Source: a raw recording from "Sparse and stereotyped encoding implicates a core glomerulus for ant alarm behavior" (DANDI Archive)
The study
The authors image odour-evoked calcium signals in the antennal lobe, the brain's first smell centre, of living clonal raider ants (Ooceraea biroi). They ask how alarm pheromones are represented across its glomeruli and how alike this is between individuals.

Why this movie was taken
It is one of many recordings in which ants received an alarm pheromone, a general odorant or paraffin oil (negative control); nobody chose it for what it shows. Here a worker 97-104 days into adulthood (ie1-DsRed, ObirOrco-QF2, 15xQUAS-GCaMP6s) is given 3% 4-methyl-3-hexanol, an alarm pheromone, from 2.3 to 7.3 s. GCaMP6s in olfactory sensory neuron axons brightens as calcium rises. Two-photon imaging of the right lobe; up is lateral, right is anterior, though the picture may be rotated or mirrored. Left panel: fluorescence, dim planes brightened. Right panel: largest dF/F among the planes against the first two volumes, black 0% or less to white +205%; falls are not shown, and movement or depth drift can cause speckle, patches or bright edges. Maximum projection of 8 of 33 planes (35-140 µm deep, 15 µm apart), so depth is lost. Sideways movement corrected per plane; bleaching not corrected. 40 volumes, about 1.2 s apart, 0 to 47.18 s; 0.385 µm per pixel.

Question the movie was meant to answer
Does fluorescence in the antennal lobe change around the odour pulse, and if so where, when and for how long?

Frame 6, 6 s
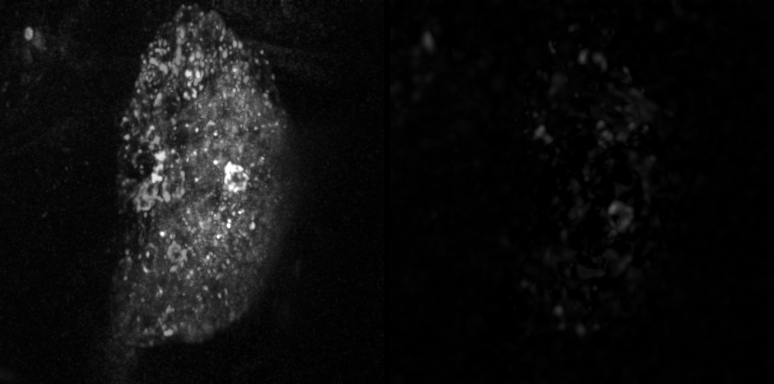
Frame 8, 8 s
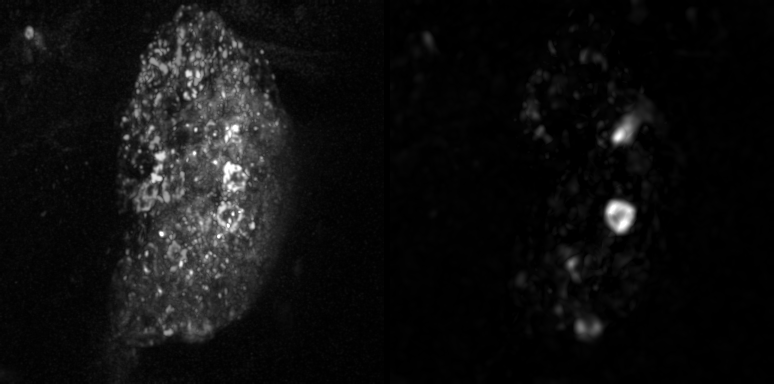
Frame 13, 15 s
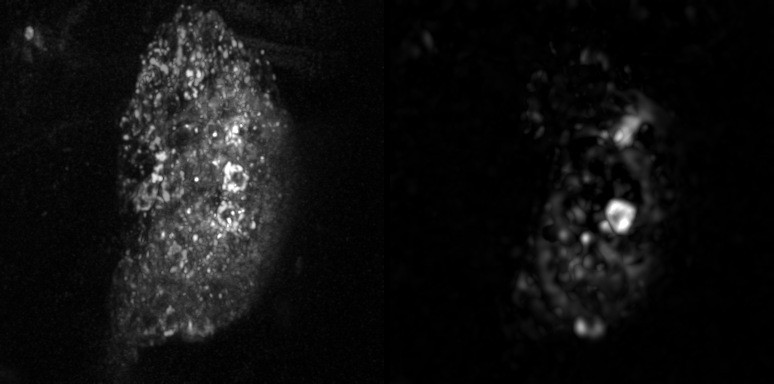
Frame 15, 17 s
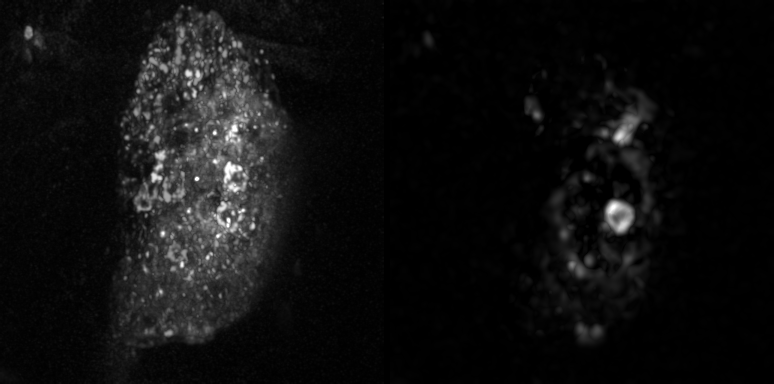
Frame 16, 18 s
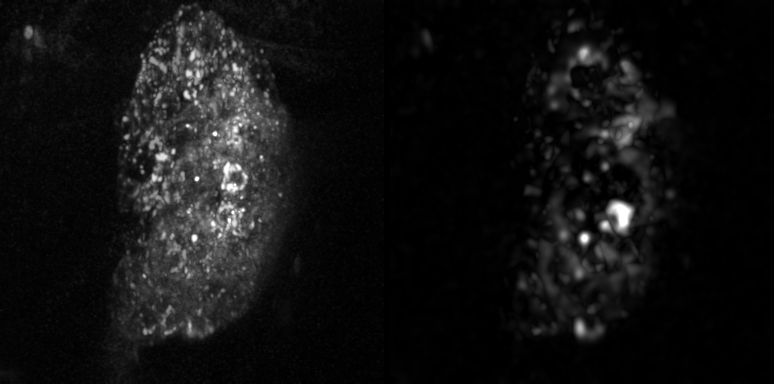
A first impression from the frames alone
Sensory axon calcium outlasts the nominal alarm pheromone pulse by about 30 s, with a flat plateau first. Seen: the ring appears faintly at 6 s, is strong by 8 s, holds about 140% dF/F to about 16 s, and is still recognisable in the view at 39 s although the nominal pulse ends at 7.3 s. It also shows in raw fluorescence. Known: GCaMP6s normally decays over a few seconds or less, so the indicator alone is a poor explanation. Inference: the signal could reflect odour lingering at the antenna, receptors that adapt little, sustained firing after the odour, or slow presynaptic calcium clearance. A persistent input could keep an alarm state going after a brief plume. Persistence is well supported; its cause is open.

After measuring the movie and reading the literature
Ant smell axons glow long after odour pulse
In four of four ants given a five-second puff of an alarm scent, calcium in some scent-sensing nerve endings faded over tens of seconds, but the odour itself was never measured, so slow odour clearance may explain it rather than a special property of the nerve cells.

The tests that would decide the cause could not be run: no odour measurement, no spikes, and no paraffin or general-odorant movie. What follows establishes a slow signal, not its mechanism or any link to an alarm state.

After a five-second puff of an alarm alcohol, the sensory axon endings in a ring-shaped glomerulus of this ant stay bright for tens of seconds. The ring reads at most 4% before frame 6, 139% at 8.5 s, 66% at 30 s and 18% at 39 s; raw fluorescence returns to baseline at about 43 s. A ring-shaped filter beats random lobe positions in frames 6-28 and intermittently to frame 33 (39 s), but not at frame 39, so the listed last frame looks like a time. The plateau is partly display clipping: unclipped pixels are flat only to 14.5 s.

Could processing have made it? The dF/F panel takes the largest value among planes, which biases it upward as the tissue wobbles, and late background reaches 28%. The ring survives because the left panel, the spatial filter and 3 of 3 movies of this ant agree. Elsewhere processing matters: of 31 large responding regions in six movies, 24 seemed persistent, but 7 of these did not decay and look like drift, leaving 17 of 31. At least one remains in 6 of 6 movies and 4 of 4 ants.

The headline duration is too generous. Half-rise comes at 7.3-8.5 s in this movie's main responders, and the authors' sister paper takes frames 1-5 as baseline because responses typically had not begun. Odour probably arrives seconds late. That delay is not constant, since the bilateral movie rises at 4.8-6.0 s. A tail of roughly 25 s remains, longer than GCaMP6s alone should give (established knowledge).

Dose gives mixed evidence. Lingering odour should last longer at higher dose. The ring did not: at 35-40 s it held 0.13 of peak at 48%, against 0.21 and 0.34 at 3%. The upper glomerulus did, with 17.4 s against 12.7 and 8.7 s. One ant and three trials, with non-proportional headspace likely, cannot settle it. Lingering odour remains the leading contributor because moth work traced earlier sustained pheromone responses to tubing.

Prolonged receptor-neuron responses are already known in many insects. The nearest paper opened, PMC11265976, says in its captions that it plots such time courses, including 90-day-old ants from the previous study, though I could not see them and the source paper was unavailable. New here is only the explicit tail measurement and one small dose comparison.

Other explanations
1. Receptor- or neuron-intrinsic persistence as main cause: about 25%. For: ring decay not lengthened by dose in 3 of 3 trials; ring and upper glomerulus differ within one movie (15.4 against 8.7 s in the 3% repeat). Against: upper glomerulus did lengthen with dose; different sensitivities to one lingering odour would also give different durations; no odour or spike record.
2. Slow presynaptic calcium clearance or indicator buffering as main cause: about 15%. GCaMP6s decay alone, about 1-2 s (established knowledge), is too short for 14 s; buffering untested.
3. Drift, wobble or projection as cause of the ring: under 3%. For: image correlation with baseline falls to 0.72 by frame 30; 7 of 24 'persistent' ROIs behave like drift; the maximum over planes biases dF/F upward. Against: ring shape and time course recur in 3 of 3 movies, beat a spatial null to 39 s, and appear in the left panel.
4. Response to air or solvent: under 5%, but no paraffin movie could be opened.
5. Late pulse with no real tail: not compatible with signal above null to 39 s if the pulse ended near 11 s (inferred end).

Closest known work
Nearest: PMC11265976 (opened, passages), same group, ant, indicator and rig; plots axon time series and sums them to frame 40. Left as new: only the explicit measurement of the tail (about 14-16 s in one ring, 3 of 3 trials) and the 3% against 48% comparison in one ant.
PMC11449909 (opened, passages): ORN discharge outlasting the stimulus reported in locust, honeybee, cockroach, moths and Drosophila; concludes earlier sustained moth pheromone responses were an artefact of odour and tubing, yet some sustained activity is likely physiological. Differs: spikes, moth and fly, controlled delivery.
PMC5960692 (opened, passages): fly ORN axon calcium with PID-checked 10 s pulses; 'prolonged' is a defined class, but most positive responses fell rapidly at offset and reached baseline within the 20 s recording. Differs: GCaMP1.3, general odorants.
PMC3499765 (opened, passages): OSN temporal dynamics depend on receptor type.
PMC9941220 (opened, passages): O. biroi alarm pheromone chemistry and behaviour, no glomerular kinetics.
PMC2841603, PMC3226658: search results only, not opened.

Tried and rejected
Late lobe patches as odour responses: they fluctuate with background. A fast spot in 16004838 (195,235) as proof of fast odour clearance: irregular patches, and negative support in the raw panel at 17-27 s (-0.04), so not used. A blanket claim that all responding glomeruli persist: rejected, 17 of 31 ROIs after removing drift-like ones. Pure transport delay: weakened by earlier rise in the bilateral movie. The dose test: ring and upper glomerulus disagree, so not decisive. Searches for supersustained and prolonged CO2-neuron papers found no direct match.

